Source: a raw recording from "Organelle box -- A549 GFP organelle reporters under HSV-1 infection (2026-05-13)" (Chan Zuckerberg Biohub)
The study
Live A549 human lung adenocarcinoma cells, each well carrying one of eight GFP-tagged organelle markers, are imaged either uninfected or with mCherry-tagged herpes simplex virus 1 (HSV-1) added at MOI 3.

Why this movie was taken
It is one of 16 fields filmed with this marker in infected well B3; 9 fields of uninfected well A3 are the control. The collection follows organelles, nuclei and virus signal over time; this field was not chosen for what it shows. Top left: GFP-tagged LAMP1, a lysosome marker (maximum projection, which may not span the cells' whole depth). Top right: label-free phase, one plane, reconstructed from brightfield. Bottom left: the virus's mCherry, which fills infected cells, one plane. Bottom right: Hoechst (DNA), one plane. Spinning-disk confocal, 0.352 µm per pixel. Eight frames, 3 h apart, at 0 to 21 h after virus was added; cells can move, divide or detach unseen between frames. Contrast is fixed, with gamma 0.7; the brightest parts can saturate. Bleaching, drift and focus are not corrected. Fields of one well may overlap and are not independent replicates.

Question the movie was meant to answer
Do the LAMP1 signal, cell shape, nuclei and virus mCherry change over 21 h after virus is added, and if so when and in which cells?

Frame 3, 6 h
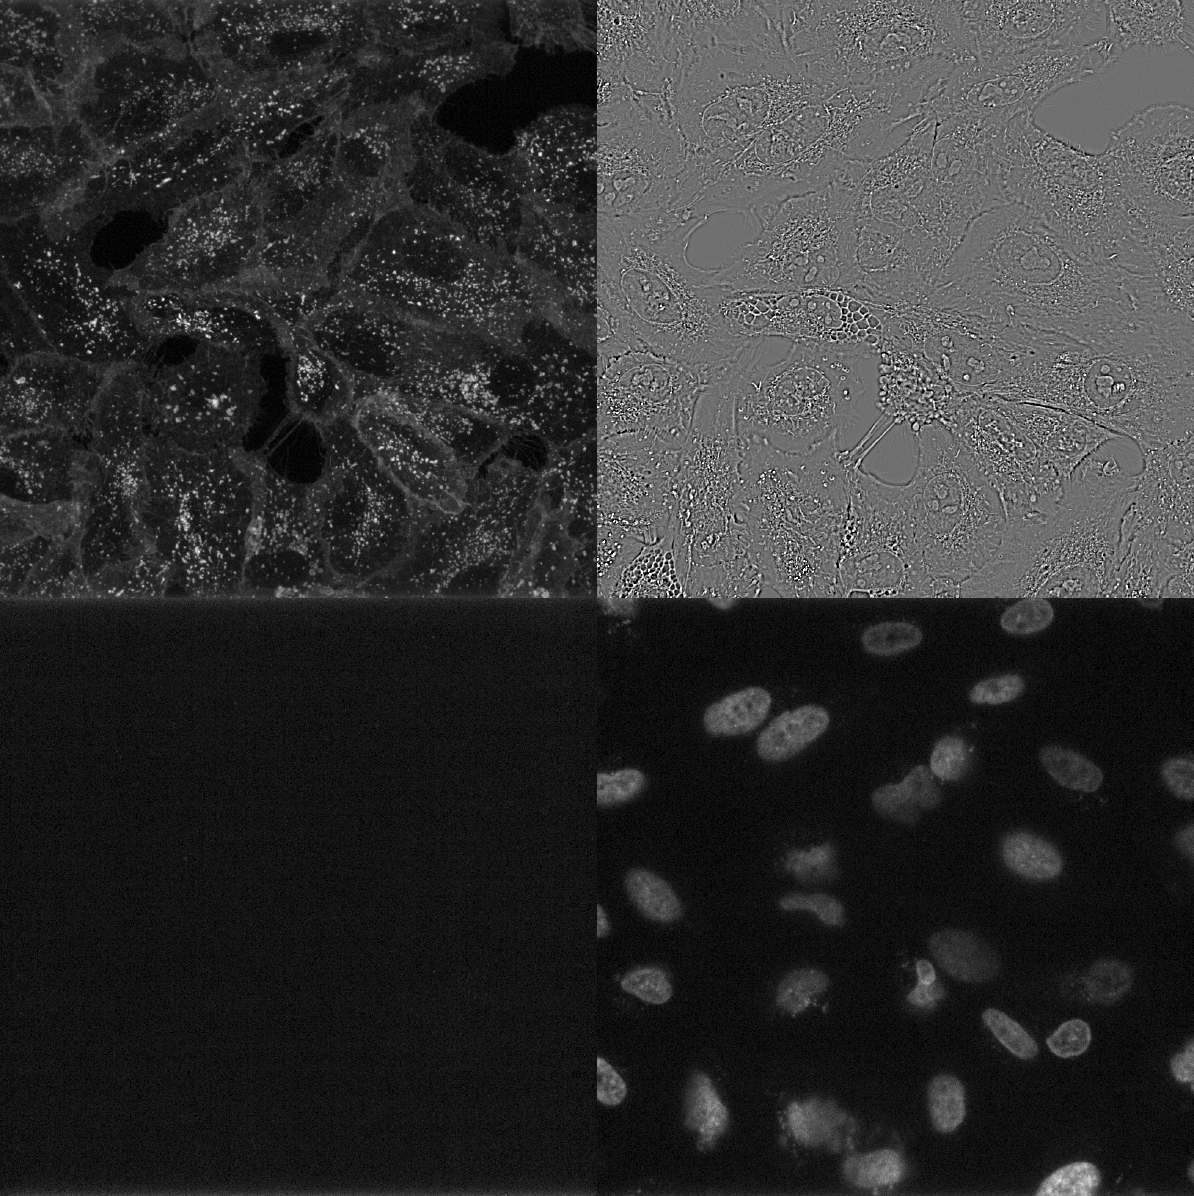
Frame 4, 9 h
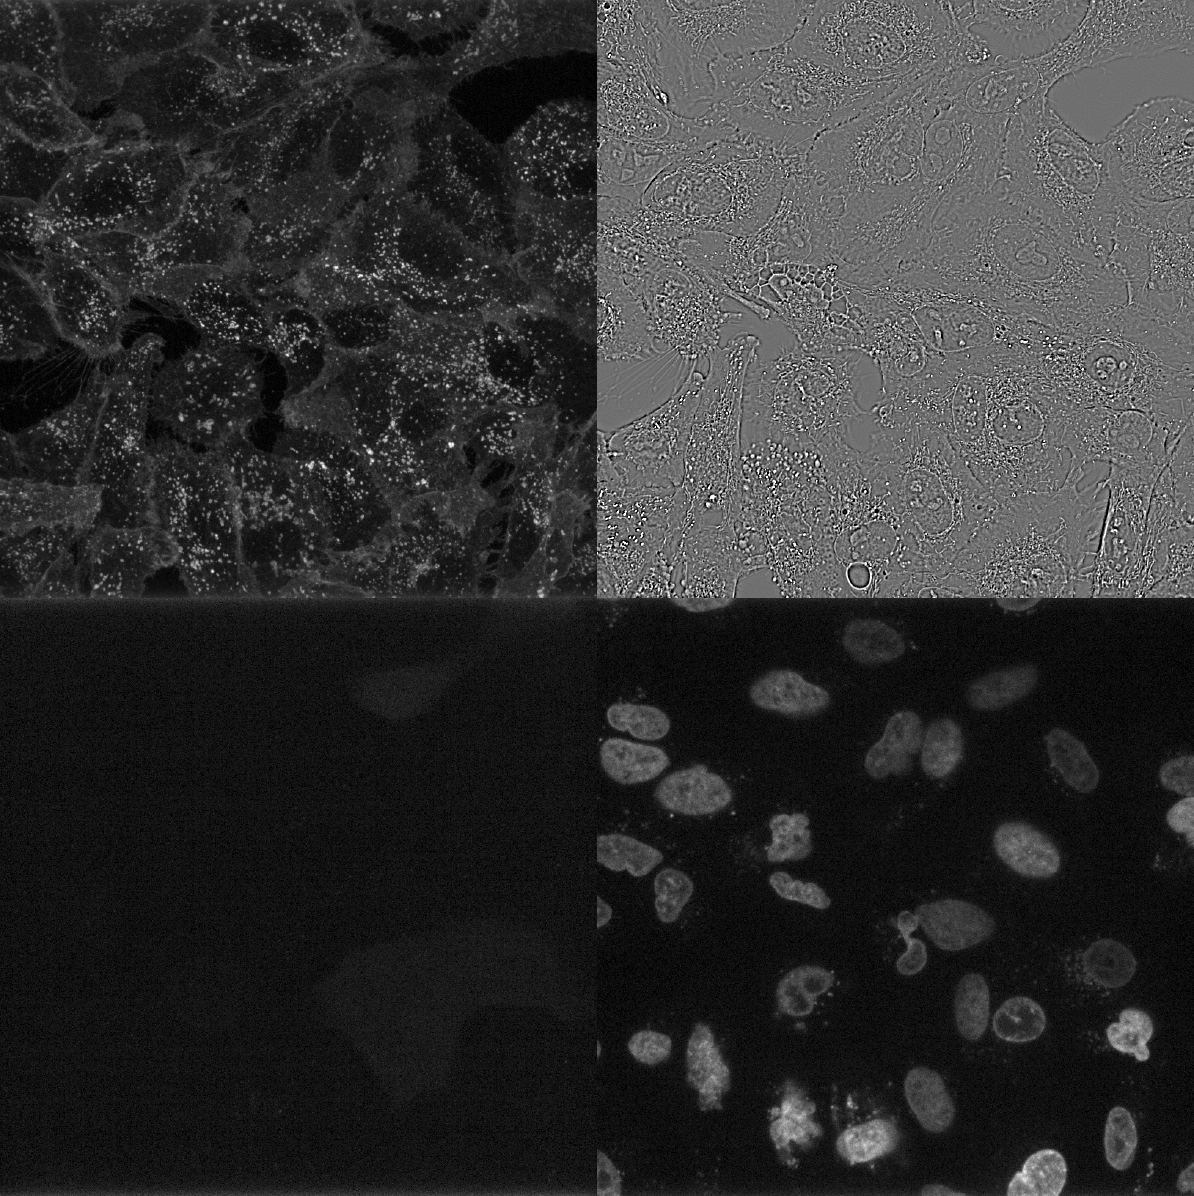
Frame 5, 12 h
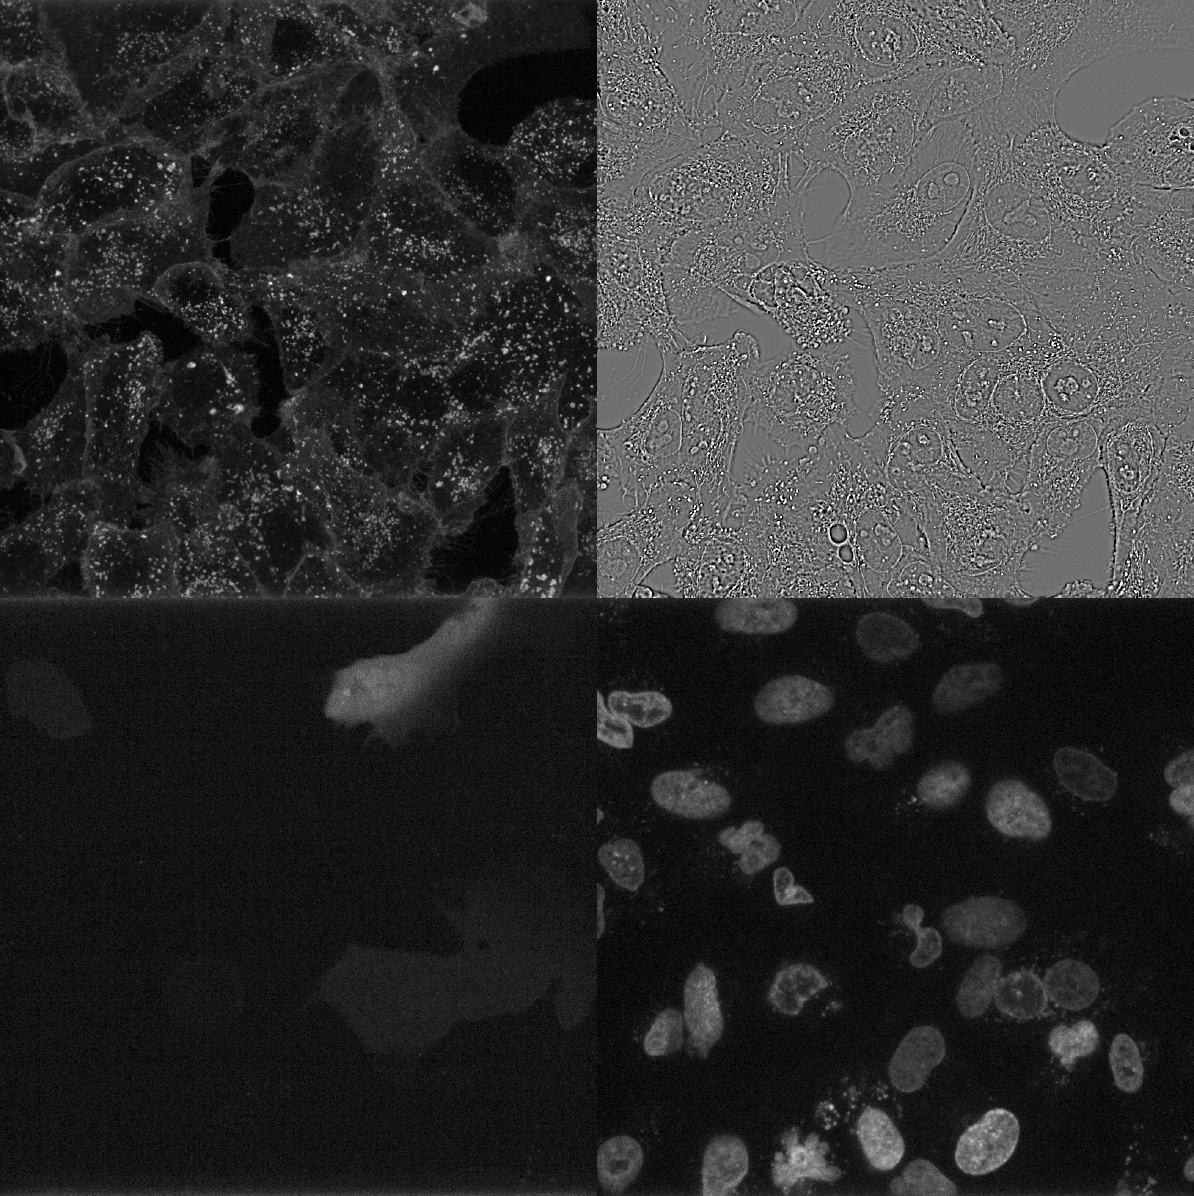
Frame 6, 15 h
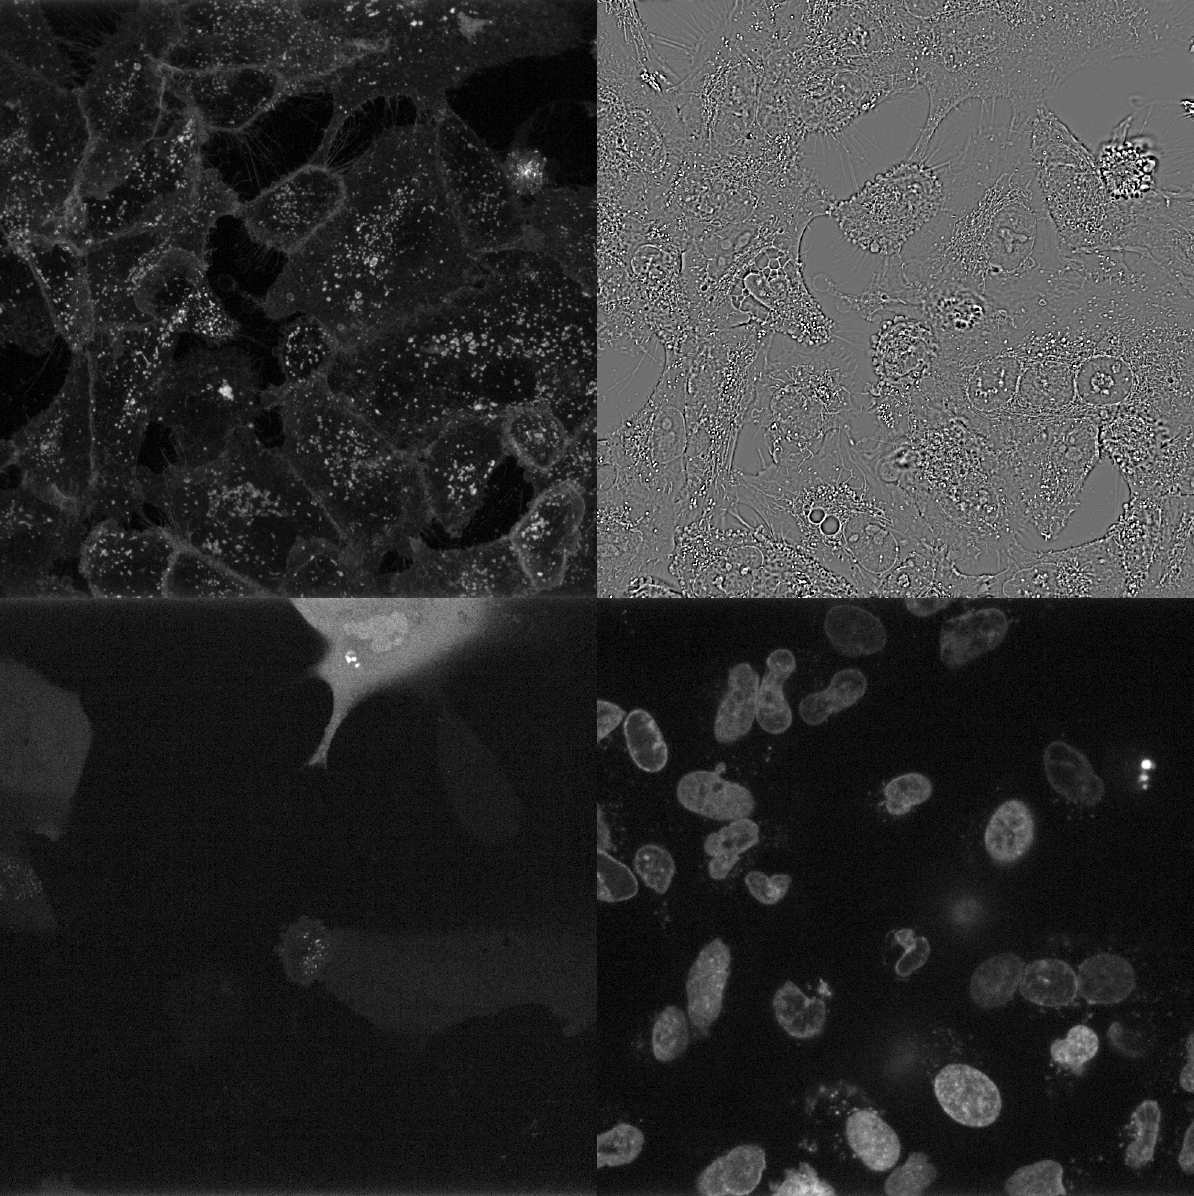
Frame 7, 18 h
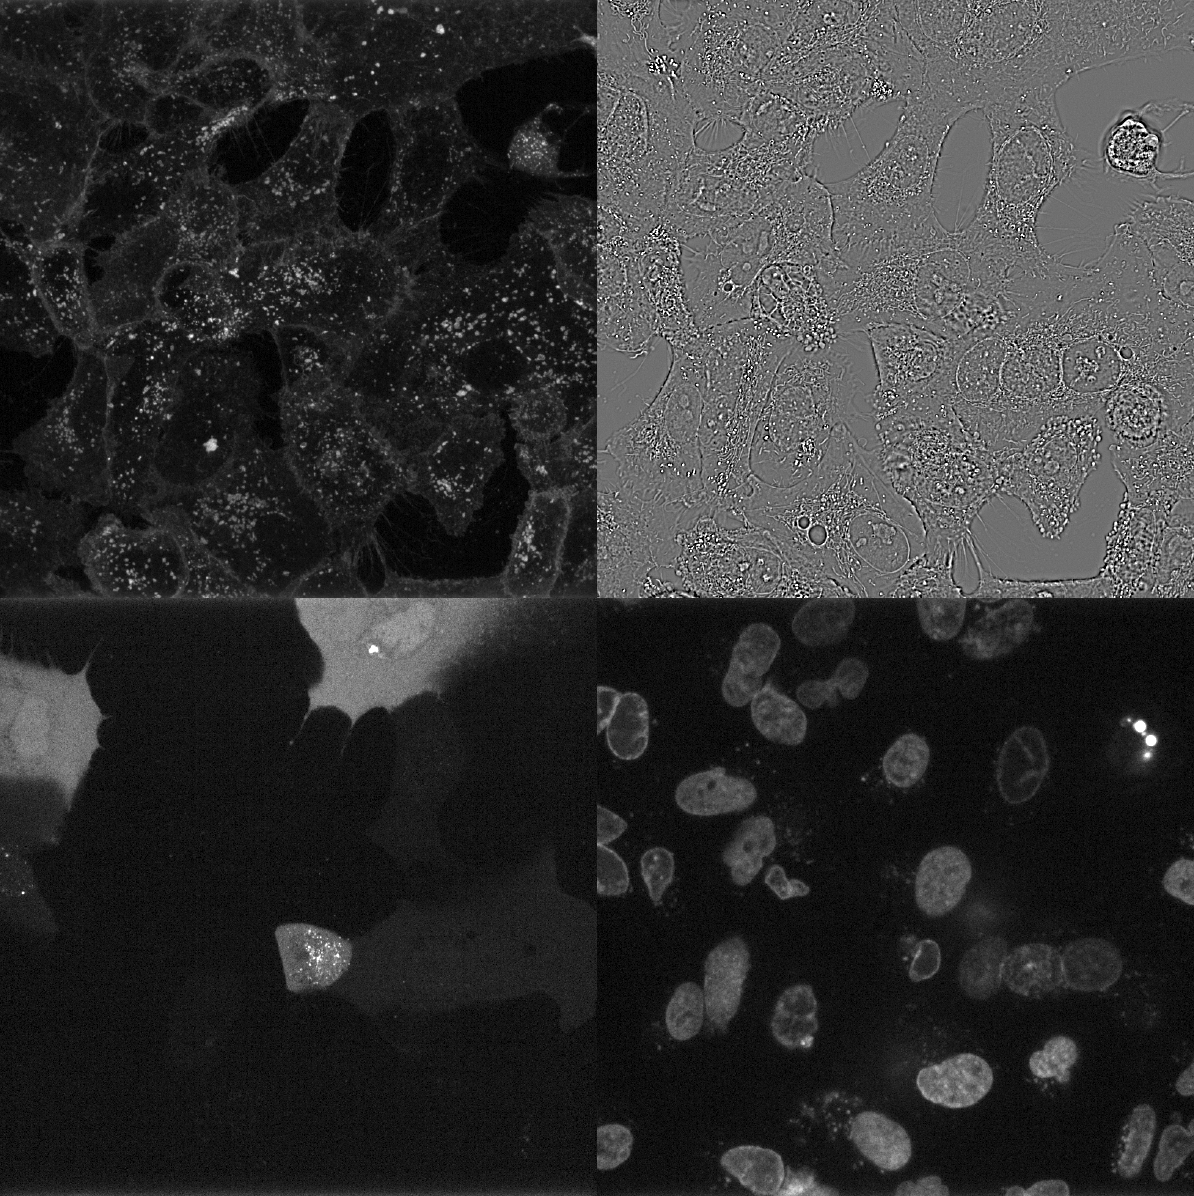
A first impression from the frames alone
Three bordered cells become one multinucleate territory by the time viral reporter is first detectable. Seen: at 6 h LAMP1-lined borders separate three cells, each with its own nucleus. At 9 h those borders are largely gone and weak, nearly even mCherry surrounds all three nuclei. The nuclei abut by 12 h and stay so through 21 h. Known: HSV-1 glycoproteins can drive cell fusion, and some mutants are strongly syncytial. Inference: fusion happened before or together with the first detectable mCherry, and nuclei then gathered, probably along microtubules. Fusion at such low reporter level is unexpected if it needs abundant viral glycoprotein. Fusion from without by incoming virions, or fusion before reporter build-up, would explain it. The fusion step itself fell between frames.

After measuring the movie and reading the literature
Three cells merge as virus signal first appears
In a herpesvirus-infected well, three lung cells that looked separate at 6 hours shared one evenly red-marked cell body at 9 hours, when the virus's marker first became clearly visible there; this early merging was seen in 2 of 8 infected patches that could be scored.

What is missing comes first. Nothing in these data tests membrane continuity directly, and nothing blocks viral fusion proteins, so fusion is inferred and its cause untested. An automatic LAMP1 border score did not fall from 6 to 9 h, but it also failed on borders plainly visible by eye; loss of borders is therefore a visual judgement.

Herpes simplex virus carries a membrane-fusing machine on its particles and later on infected cells. At 6 h three nuclei appear to sit in three outlined cells. At 9 h no inner outline is seen in LAMP1 or phase, and faint mCherry fills one territory round all three. The strongest measurement is continuity: along lines between the nuclei mCherry stays within 30-47 units at 9 h and 61-81 at 12 h, while the same measure crosses from 96 to 1,349 at a touching, unfused cell. Separate cells can nevertheless have similar brightness. Two nuclei are adjacent at 9 h, the third joins by 12 h, and the row lasts to 21 h.

How common is it? Of 14 first-appearing territories in four fields of one well, 8 could be scored, and 2 of 8 were multinucleate when first seen: this one, and one in B_3_14 formed from neighbours between 3 and 6 h. Six began with one nucleus. Early fusion is therefore occasional. Controls lack any cytosolic marker and cannot give a background rate.

Could processing produce it? LAMP1 is a maximum projection, which can hide or shift borders and is a real weakness of that panel. mCherry and Hoechst are single planes, so projection cannot create mCherry continuity, though one plane can miss a thin membrane, and downsizing can blur a narrow dark gap. Three-hour sampling hides the step itself. Illumination bands do not follow the territory.

Cause: fusion by incoming virions fits poorly, because a strain known for it fused CHO-nectin-2 cells by 30-45 min, but those are other cells. Dim mCherry does not show scarce glycoprotein: promoter and strain are unrecorded. Ordinary fusion by newly made glycoproteins is the simplest account. Which cell was infected first is not settled; chromatin and 6 h red signal overlap controls.

Nearest known work opened is a review describing fusion of infected with adjacent uninfected cells. What remains new is small: in two territories, merging fell in the same three-hour interval as first visible reporter. Imaging every few minutes with two cytosolic colours, with and without a block on viral protein synthesis, would decide.

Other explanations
1. Fusion from without by incoming virions (about 8%). Against: cells look bordered at 6 h, whereas ANG path at MOI 50 fused CHO-nectin-2 cells visibly by 30-45 min and strongly by 3 h under cycloheximide; 6 of 8 territories begin with one nucleus. Different cells and possibly strain; fusion by newly released virions is not excluded. The remaining 8% of real fusion has other or unknown cause.
2. Three unfused cells of similar brightness (about 8%). For: the LAMP1 score shows no drop; two separate territories at 12 h read 60 and 65-80. Against: no mCherry step on either line, borders not visible in LAMP1 or phase, three nuclei in a row for 9 h.
3. Failed division or an already multinucleate A549 cell (about 4%). Against: three outlines at 6 h by eye. The small nucleus could not be traced surely from 3 h.
4. Lowered surface LAMP1 or projection hides borders: can explain the LAMP1 panel alone, not the mCherry continuity.
5. Microtubule-driven gathering: gathering shown, mechanism untested.

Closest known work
Nearest opened: PMC13556964 (selected passages), a review stating that gB, gD, gH and gL on infected cells fuse them with adjacent uninfected cells. Same: the process. Left as new: only its timing against first visible reporter in live A549 cells, in 2 of 8 territories.
PMC1779275 (selected passages): ANG path fusion from without in CHO-nectin-2 cells, visible by 30-45 min, about 27% fused at 3 h with cycloheximide. Same: early multinucleation. Differs: fixed cells, MOI 50, no protein synthesis, earlier.
PMC3131258 (selected passages): fusogenic HSV-1 RH2 makes large syncytia in SAS cells at 24-48 h. Differs: late, selected strain.
PMC6570482 (selected passages): cell-to-cell variation in HSV-1 expression; no fusion in the passages returned.
PMC10892784 (not opened, abstract only): hyperfusogenic ANG gB.

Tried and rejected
LAMP1 border score on internuclear lines in infected and control fields: did not separate visible borders from lost ones, so not used. Red excess before fusion: small at 6 h, controls as high. Rim/core chromatin as an infection mark: overlaps controls. A check segmentation of nucleus 1 at 18 h and territory areas at 18-21 h leaked or failed; unused. Control rate of border loss or touching nuclei: not measured, no cytosolic marker in controls. Illumination bands and bright panel edges: territory lies inside them. Dim plateau of early syncytia: two cases, too few.

